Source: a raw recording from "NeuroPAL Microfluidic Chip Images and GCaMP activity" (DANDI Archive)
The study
The authors use NeuroPAL C. elegans, whose colour code lets neurons be identified in a separate still image, and image calcium in the head to ask how activity across the identified neurons represents chemical stimuli.

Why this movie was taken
It is one of many similar recordings, each of a different worm given two odours and a salt, and was not chosen for what it shows. The animal is a young adult (20190929_06, strain OH16230), semi-immobilized in a microfluidic chip. GCaMP6s is in the nuclei of all neurons; the round spots are nuclei, brighter when calcium rises. Pulses: 2-butanone (odour) 19.8 to 29.8 s, 160 mM NaCl 79.8 to 89.8 s, 2,3-pentanedione (odour) 139.8 to 149.8 s. Single grey panel, spinning-disk confocal, maximum projection of 21 planes 1.5 µm apart, so nuclei at different depths can overlap. Four volumes a second, 3 averaged per frame (0.75 s a frame); 240 frames, 0 to 179.2 s. Pixels are given as 0.267 µm; the picture is enlarged 2x and may be rotated or mirrored. Contrast is fixed, gamma 0.7, background already zero; motion and bleaching are not corrected. Fine specks behind the brain are probably autofluorescent gut granules. No neuron is named in the frames.

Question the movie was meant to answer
Does the brightness of any head nuclei change in relation to the chemical pulses, and if so which and when, as distinct from spontaneous activity, movement or bleaching?

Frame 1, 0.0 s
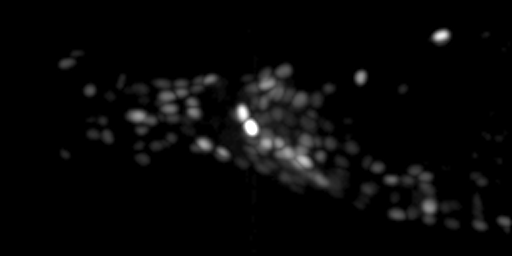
This is the head nervous system of a young adult worm, seen as neuronal nuclei. An anterior group lies toward the nose. Behind a nearly nucleus-free gap, probably the nerve ring neuropil where processes synapse, come the densely packed main head ganglia, and a sparser group trails back, probably retrovesicular ganglion and ventral cord neurons.

Amphid sensory neurons extend ciliated dendrites to the nose, and signals pass through interneurons to motor neurons. In other work, AWC neurons lose calcium when attractive odour arrives and rise on its removal (PMC3426523), attraction to butanone and pentanedione needs different AWCs though both cells respond (PMC12324235), and ASEL and ASER respond to salt rises and falls respectively (PMC6333676). Calcium entering the soma spreads to the nucleus, where GCaMP6s reports it with some smoothing. The three pulses therefore test both onset and offset responses.

No stimulus has arrived yet, so this is baseline. Two adjoining nuclei just behind the gap are brightest, both saturated at their centres, and an isolated nucleus far behind the ganglia is nearly as bright, while most are dim. These cells may hold high calcium, but one frame cannot separate that from strong reporter expression, and their identities are unknown. Their later changes, before and after 19.8 s, will help distinguish spontaneous activity from chemical response.

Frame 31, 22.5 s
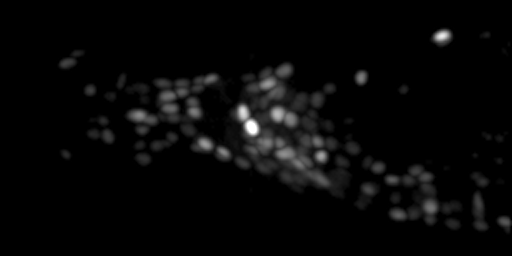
Two adjoining neurons in the middle of the main ganglia raise their calcium as butanone arrives. Both are dim at 19.5 s; the anterior one starts at about 21.0 s and the posterior one at 21.8 s, and by 22.5 s they stand roughly four- and sixfold above baseline while neighbours hold position. They are candidate odour-onset cells, perhaps sensory. Another nucleus, behind and ventral to them, flashes briefly at 20.2 s, before either, perhaps sensing the flow change rather than the odour. Two cells at the nerve-ring gap, one beside it and one just behind its ventral border, also begin to rise. An elongated ventral nucleus, bright throughout baseline, loses over half its signal between 20.2 and 22.5 s. This is the sign expected of an odour-suppressed cell such as AWC, but one pulse proves none of these.

The round nucleus near that fading cell rises with its smaller neighbour, as both did at 3.7 to 7.5 s, when the anterior cell of the bright pair and the cell just behind the pair dipped. This probably reflects a shared network state with opposing groups rather than a direct response. The isolated nucleus far behind the ganglia dims by 7.5 s and recovers before the pulse, so its changes have a spontaneous precedent.

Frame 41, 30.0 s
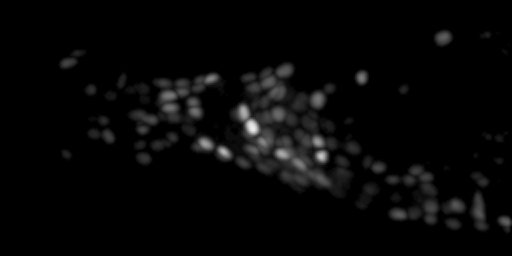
The two odour-onset candidates let their calcium fall while butanone is still present, so their response is transient, as expected if the cells adapt or are inhibited by the circuit. They decay differently: the posterior nucleus has lost over half its rise by 24.0 s, while its anterior neighbour stays near its peak to about 26 s and then declines to 30.0 s. That makes a matched left-right pair less certain, though the two sides can differ. The neuron behind the ventral gap-border cell and the one beside the gap respond more slowly, reaching about three times baseline at 24 to 26 s before falling.

A bright anterior neuron shuts down during the odour, losing about two thirds of its signal between 22.5 and 28.5 s while its neighbours hold. Odour may drive this, or an internal change may.

The brightest pair also loses signal, the anterior cell steadily and the saturated one visibly by 30.0 s. The round nucleus and its smaller neighbour peak near 27 s and a more dorsal cell behind them brightens slowly, so opposing groups change together and bleaching alone is unlikely. The isolated posterior nucleus fades again, as it did before any odour, so this is probably spontaneous.

Butanone left only at 29.8 s, too recently to judge an offset rebound.

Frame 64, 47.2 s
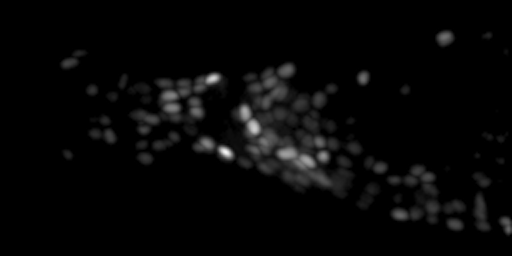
Butanone removal is followed by a mix of quick decay and slow recovery. The anterior odour-onset candidate loses its remaining calcium by 33.0 s, so its signal outlasted its partner's but ended with the odour, and the two slower cells at the nerve-ring gap fall with it. The more dorsal cell farther back peaks at 31.5 s and falls by 36.0 s.

The elongated ventral neuron that butanone suppressed now recovers. It stays low to about 34 s, then climbs steadily to its pre-odour level by 47.2 s. AWC calcium in other work rises transiently on odour removal (PMC3426523); this slower return, without a clear overshoot, looks more like release from suppression. A neuron just in front of it, adjoining a steadily bright nucleus, also fell during the odour and recovers on a similar course. One posterior ventral neuron rises from about 34 s to a peak near 39 s, a late offset response or a spontaneous event.

Two neurons bordering the nerve-ring gap, one dorsal and one ventral, ramp up steadily to 47.2 s, perhaps reflecting a slow network state. The saturated cell keeps declining, and the round nucleus and its small neighbour dim and flare again at 44.2 s. The isolated posterior cell peaks at 39.0 to 41.2 s and falls, continuing its earlier spontaneous fluctuations.

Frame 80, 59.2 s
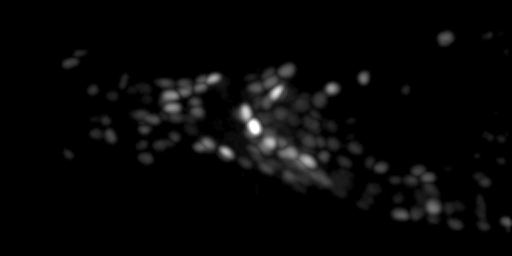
The head network appears to switch state with no chemical change, about 20 s after butanone left and well before salt. The formerly saturated cell of the brightest pair begins to recover at about 49 s and saturates again by 53.2 s, and its partner follows. A cell just behind the pair and a neuron in the sparse posterior ventral group climb with them from about 50 s. Meanwhile the two neurons bordering the nerve-ring gap stop ramping and lose calcium gradually, and the round ventral nucleus and its small neighbour dim by 51.0 s, joining the falling side. An elongated dorsal neuron starts climbing at nearly the same time, and a dorsal cell farther back joins after about 52 s.

The nuclei hold position, and opposite changes rule out bleaching as the main cause. In other whole-brain recordings, opposing groups track forward and reversal motor commands; this is probably a similar switch, though neither identities nor behaviour are known here. Because the bright pair recovers without a stimulus, its decline around butanone could have been spontaneous, or biased by the odour.

The elongated ventral neuron levels off near 50 s, close to its pre-odour level, completing its recovery.

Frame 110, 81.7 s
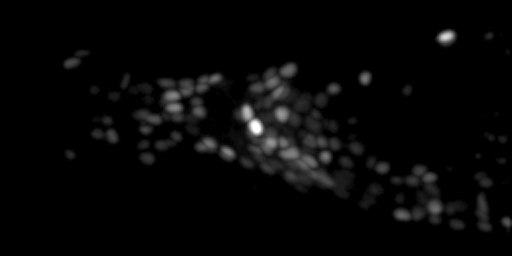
One neuron in the middle of the main ganglia raises its calcium steeply as salt arrives. Its round nucleus stays dim through 80.2 s, begins to rise at 81.0 s and is about threefold brighter at 81.7 s, under 2 s into the pulse, while its neighbours hold position. It is the anterior butanone candidate again, so it is not tuned to salt alone. ASEL remains possible, since in other work an odour can recruit it too (PMC4577979), but so do other salt-sensing cells such as ASH (PMC8429449). The elongated ventral neuron that faded with butanone loses calcium at the same time; AWC, or a cell inhibited by the circuit, could show this sign for both chemicals. The cell that flashed as butanone switched on gives a much weaker blip at 80.2 s.

The round ventral nucleus behind it and its small neighbour also brighten, as they did at butanone, but their flares before any chemical make a salt response uncertain. The isolated posterior cell brightens too, after a similar unprompted peak near 66 s.

The elongated dorsal neuron and the dorsal cell farther back fall together by 66.7 s, flare again near 75 s and are fading as salt arrives. They share brief spontaneous transients that roughly alternate with the isolated cell, so their earlier rise was not a sustained state switch.

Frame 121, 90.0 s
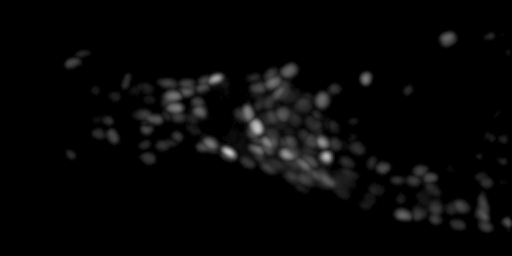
The salt-onset candidate gives a transient response: its calcium stays high from 82.5 to 85.5 s, declines from about 86 s and is near baseline by 90.0 s. The fall begins while salt is still present, fitting a cell that adapts, as ASEL can, though its identity remains unproven. Its posterior neighbour, which answered butanone strongly, gives only a small rise peaking at 82.5 s and gone by 85.5 s. The neuron behind the ventral gap-border cell and the one beside the gap, which rose with butanone, do not respond to salt. The elongated ventral neuron fades to about a third of its pre-salt level and does not recover during the pulse.

A broader network switch accompanies this. Both cells of the brightest pair lose calcium, while the dorsal and ventral neurons bordering the nerve-ring gap rise from about 84 s. The round ventral nucleus and its neighbour peak near 87 s and remain raised, and in the posterior ventral group one neuron fades as a neighbour brightens. The same opposition accompanied butanone; chemicals may bias the switch's timing, but two coincidences cannot prove it, since a similar brief change preceded any chemical.

Salt left only at 89.8 s, too recently to judge offset responses.

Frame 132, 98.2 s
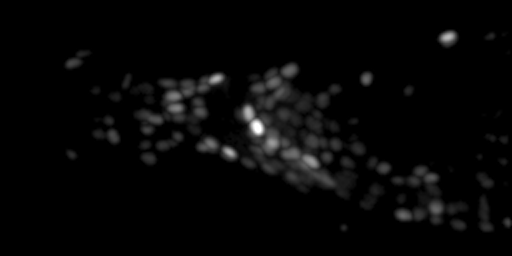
A ventral neuron raises its calcium as salt leaves, the clearest salt-offset candidate so far. Its elongated nucleus is dim at 89.2 s, begins to rise at about 90 s and is strong from 93.0 s onward, while its neighbours hold position. It lies where the cell faded during salt, and the same cell fell and recovered around butanone, though more slowly. It returns close to its pre-salt level without overshoot, so this may be release from suppression; responses to an odour as well as salt fit AWC better than a purely salt-tuned ASER. A dim mid-ganglion nucleus just ventral to the onset candidates also responds, tripling between 89.2 and 93.0 s and fading by 97 s.

The network state also reverses. The posterior cell of the bright pair recovers from about 92 s and is near saturation by 96 s, its partner rises more modestly, and the ventral gap-border neuron declines, the dorsal one only later. A cell just behind the pair and one posterior ventral neuron then brighten, as they did in the unprompted switch near 50 s, and the round ventral nucleus and its small neighbour fade by 93.0 s. That switch came about 20 s after butanone left and this one within 4 s of salt removal, so a fixed offset response is unlikely.

The isolated posterior cell flares after 95.2 s, probably spontaneously.

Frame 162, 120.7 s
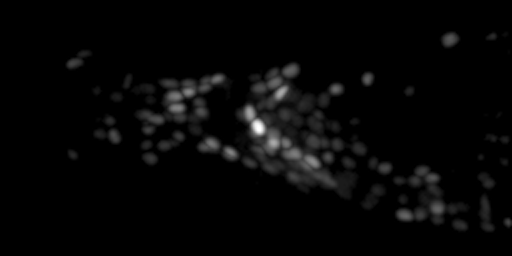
The head network settles into the state it entered after salt left, then produces a spontaneous burst. The dorsal and ventral neurons bordering the nerve-ring gap lose calcium gradually over about 20 s, while the posterior cell of the brightest pair stays at or near saturation and its partner declines only slowly. A brief partial reversal comes near 111 s with no chemical: the cell just behind the pair dips by about a third as the round ventral nucleus and its small neighbour flare, and both recover by 117 s. The opposition between the two groups therefore continues, and bleaching would not produce it.

The salt-offset candidate stays bright, declining only slowly, so its recovery looks more like a return to tonic activity than a brief rebound. It does not follow the reversal at 111 s.

The isolated posterior cell stays high to about 105.7 s, then fades by 113.2 s. Between 117.0 and 120.7 s the elongated dorsal neuron and the dorsal cell farther back flare together, as at 75 s, again after the isolated cell has dimmed. One anterior neuron joins them. With pentanedione still 19 s away, this is probably a shared internal drive, which any coincident onset response must be judged against.

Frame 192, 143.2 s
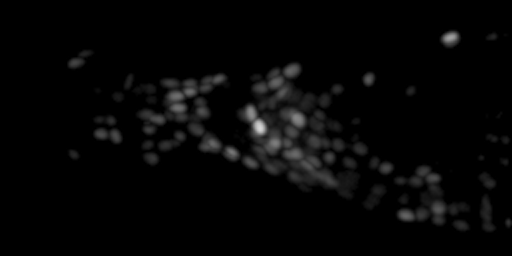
Pentanedione drives several of the neurons that answered butanone. In the middle of the main ganglia the posterior butanone candidate rises from 141.8 s to about seven times baseline at 142.5 s, under 3 s into the pulse, whereas its anterior neighbour, which answered butanone and salt, barely changes. The neuron behind the ventral gap-border cell and the one beside the gap rise again; neither answered salt, so they look odour-selective. The dim nucleus that rose after salt, and one near the nose, rise too. The head drifts far too little to explain these changes.

The elongated ventral neuron loses calcium over the same few seconds. Suppression of one cell by both odours and salt favours AWC over ASER, and both AWCs respond to these odours in other work (PMC12324235), though a shared inhibitory drive remains possible.

Before the odour, the dorsal burst peaks near 124.5 s and decays. Near 133 s the round ventral nucleus and its neighbour flare as the bright pair and the cell behind it dip, a network reversal without a chemical. The elongated ventral neuron holds steady through it, so its suppression is not simply that state. The isolated cell also flares near 132 s, so its new rise at 143.2 s is probably spontaneous.

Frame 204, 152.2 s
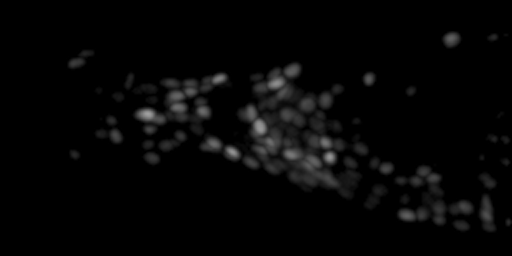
Pentanedione's responders outline the odour's presence. The round mid-ganglion neuron loses nearly half its rise by 149.2 s, fitting partial adaptation, then drops to near baseline by about 154 s once the odour leaves; its response is far more sustained than to butanone. Its dimmer ventral neighbour falls early, partly regains and also ends with the odour. The neuron behind the ventral gap-border cell keeps rising to about 148 s, and it, the gap-side cell and the one near the nose stay raised to 149.2 s. All three fall sharply by 150.7 to 152.2 s, so odour probably sustains them, directly or through the circuit.

Odour removal at 149.8 s brings new changes. One anterior neuron, the cell that shut down during butanone and has stayed low since, starts to rise at 149.2 to 150.0 s and is over fourfold brighter by 152.2 s. This may be an offset response or a return to a sustained active state. The elongated ventral neuron begins recovering by 151.5 s, as an AWC-like cell would.

The bright pair declines as the gap-border cells rise, posterior ventral neighbours change in opposite directions, and the round ventral nucleus and its neighbour flare from about 147 to 150 s. This third switch near a pulse starts later than the first two and resembles unprompted ones, so stimulus bias stays uncertain. The isolated cell then fades, probably on its own cycle.

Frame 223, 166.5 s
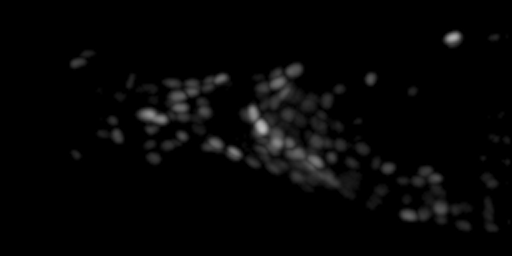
The head network switches back again after pentanedione leaves. The posterior cell of the bright pair regains calcium from about 156.7 s and is strong by 162.0 s, its partner follows, and the cell just behind them brightens from about 159 s. The gap-border neurons decline gradually, in the posterior ventral group one neuron fades as its neighbour rises, and the round ventral nucleus and its neighbour, on the opposing side, are low by 156.7 s. The same set reversed about 20 s after butanone and within 4 s of salt removal, so this is probably an internal state returning at a variable delay, not an offset response.

The anterior offset candidate stays high to about 159 s, then declines slowly while an adjoining neuron rises. Its rise at odour removal still fits an offset response, but its decay coincides with the network switch. The elongated ventral neuron recovers by about 156.7 s and stays raised, again resembling a return to tonic activity.

The isolated posterior cell flares from 162.0 s, probably spontaneously.

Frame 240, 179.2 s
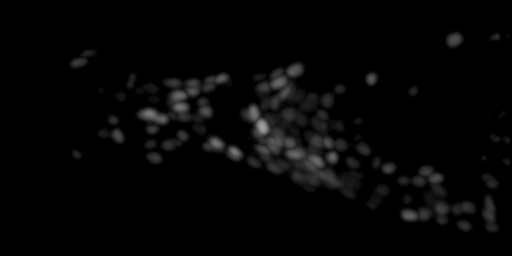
The head network ends by drifting out of its post-odour state with no chemical change, more than 20 s after pentanedione left. The brightest pair loses calcium gradually from about 171 s, and the cell just behind it fades by 174.7 to 177.0 s, as does one posterior ventral neuron. On the opposing side the round ventral nucleus and its small neighbour flare near 175 s and are fading by 179.2 s, and an elongated cell at the rear of the posterior group brightens with them. The gap-border neurons stay nearly steady, so they follow the switch less strictly. This unprompted reversal resembles those near 5 and 133 s and weakens the case that chemicals are needed for it.

The isolated posterior cell falls from about 171 s, keeping its own cycle.

Overall, the best stimulus-linked candidates are the fast mid-ganglion onset rises, the odour-selective cells at the nerve-ring gap, which answered both odours but not salt, and the elongated ventral neuron, suppressed by all three chemicals and recovering after each. Repetition across pulses makes coincidence less likely, although each chemical came only once.

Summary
Odours and salt reach the worm's amphid sensory neurons at the nose, and their signals pass through interneurons to motor neurons; nuclear GCaMP6s reports each cell's calcium, somewhat smoothed. Two adjoining mid-ganglion neurons rose 1 to 3 s into butanone. The anterior one rose again with salt (from 81.0 s) but not pentanedione; the posterior one rose weakly with salt and strongly with pentanedione (142.5 s). Two cells at the nerve-ring gap rose with both odours, not salt. An elongated ventral neuron faded with all three chemicals and recovered after each: from 34 to about 50 s after butanone, at once after salt, and from about 151 s after pentanedione. A bright anterior neuron shut down during butanone and returned as pentanedione left. Meanwhile the bright pair opposed the round ventral nucleus and its neighbour, and more loosely the gap-border cells, around pulses and also without them (near 5, 50, 111, 133 and 175 s). The isolated posterior cell and the dorsal cells flared repeatedly without stimulus.

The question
Yes for several nuclei, with limits. Mid-ganglion onset rises occur at 21 to 22.5, 81 to 82.5 and 141.8 to 142.5 s; the gap cells rise from 21.8 and 141.8 s; the ventral neuron falls at every onset and recovers after every offset, yet holds steady through unprompted network reversals. A dim mid-ganglion nucleus rose after salt (90.7 to 97 s) and during pentanedione, and the anterior neuron brightened from 149.2 to 150.0 s. The head drifted only slowly and changes went both ways, so neither movement nor bleaching explains these fast events. A sister worm given the same pulses likewise had a mid-ganglion nucleus answering butanone and salt but not pentanedione, and another cell answering both odours but not salt. Each chemical came once and projected nuclei overlap, so coincidence remains possible for single events, and no responder can be named from these frames.

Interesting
1. The bright pair lost calcium around all three chemicals while the opposing group rose, then recovered after variable delays. The opposing round nucleus rose within 2 s of butanone and salt but only 7 s into pentanedione. Chemicals may bias an internal, perhaps motor-command, state. Confidence is low, because similar reversals occurred unprompted. Repeated pulses at random times, compared with buffer-only switches, would test this, as would NeuroPAL identities.

2. One ventral neuron is suppressed by two odours and salt, then returns to tonic activity without clear overshoot. It may be AWC-like, or may receive shared inhibition. Confidence is high for the pattern and low for its identity. Identifying it by NeuroPAL, then repeating the pulses in *unc-13* mutants, which have impaired synaptic transmission, would separate direct from circuit responses.

3. One mid-ganglion nucleus flashed at 20.2 s, about 0.7 s before the butanone responders, and gave much smaller blips at 80.2 and 140.2 s. It may sense the flow change and habituate. Confidence is low, as later blips are weak. Buffer-to-buffer switches would test it.

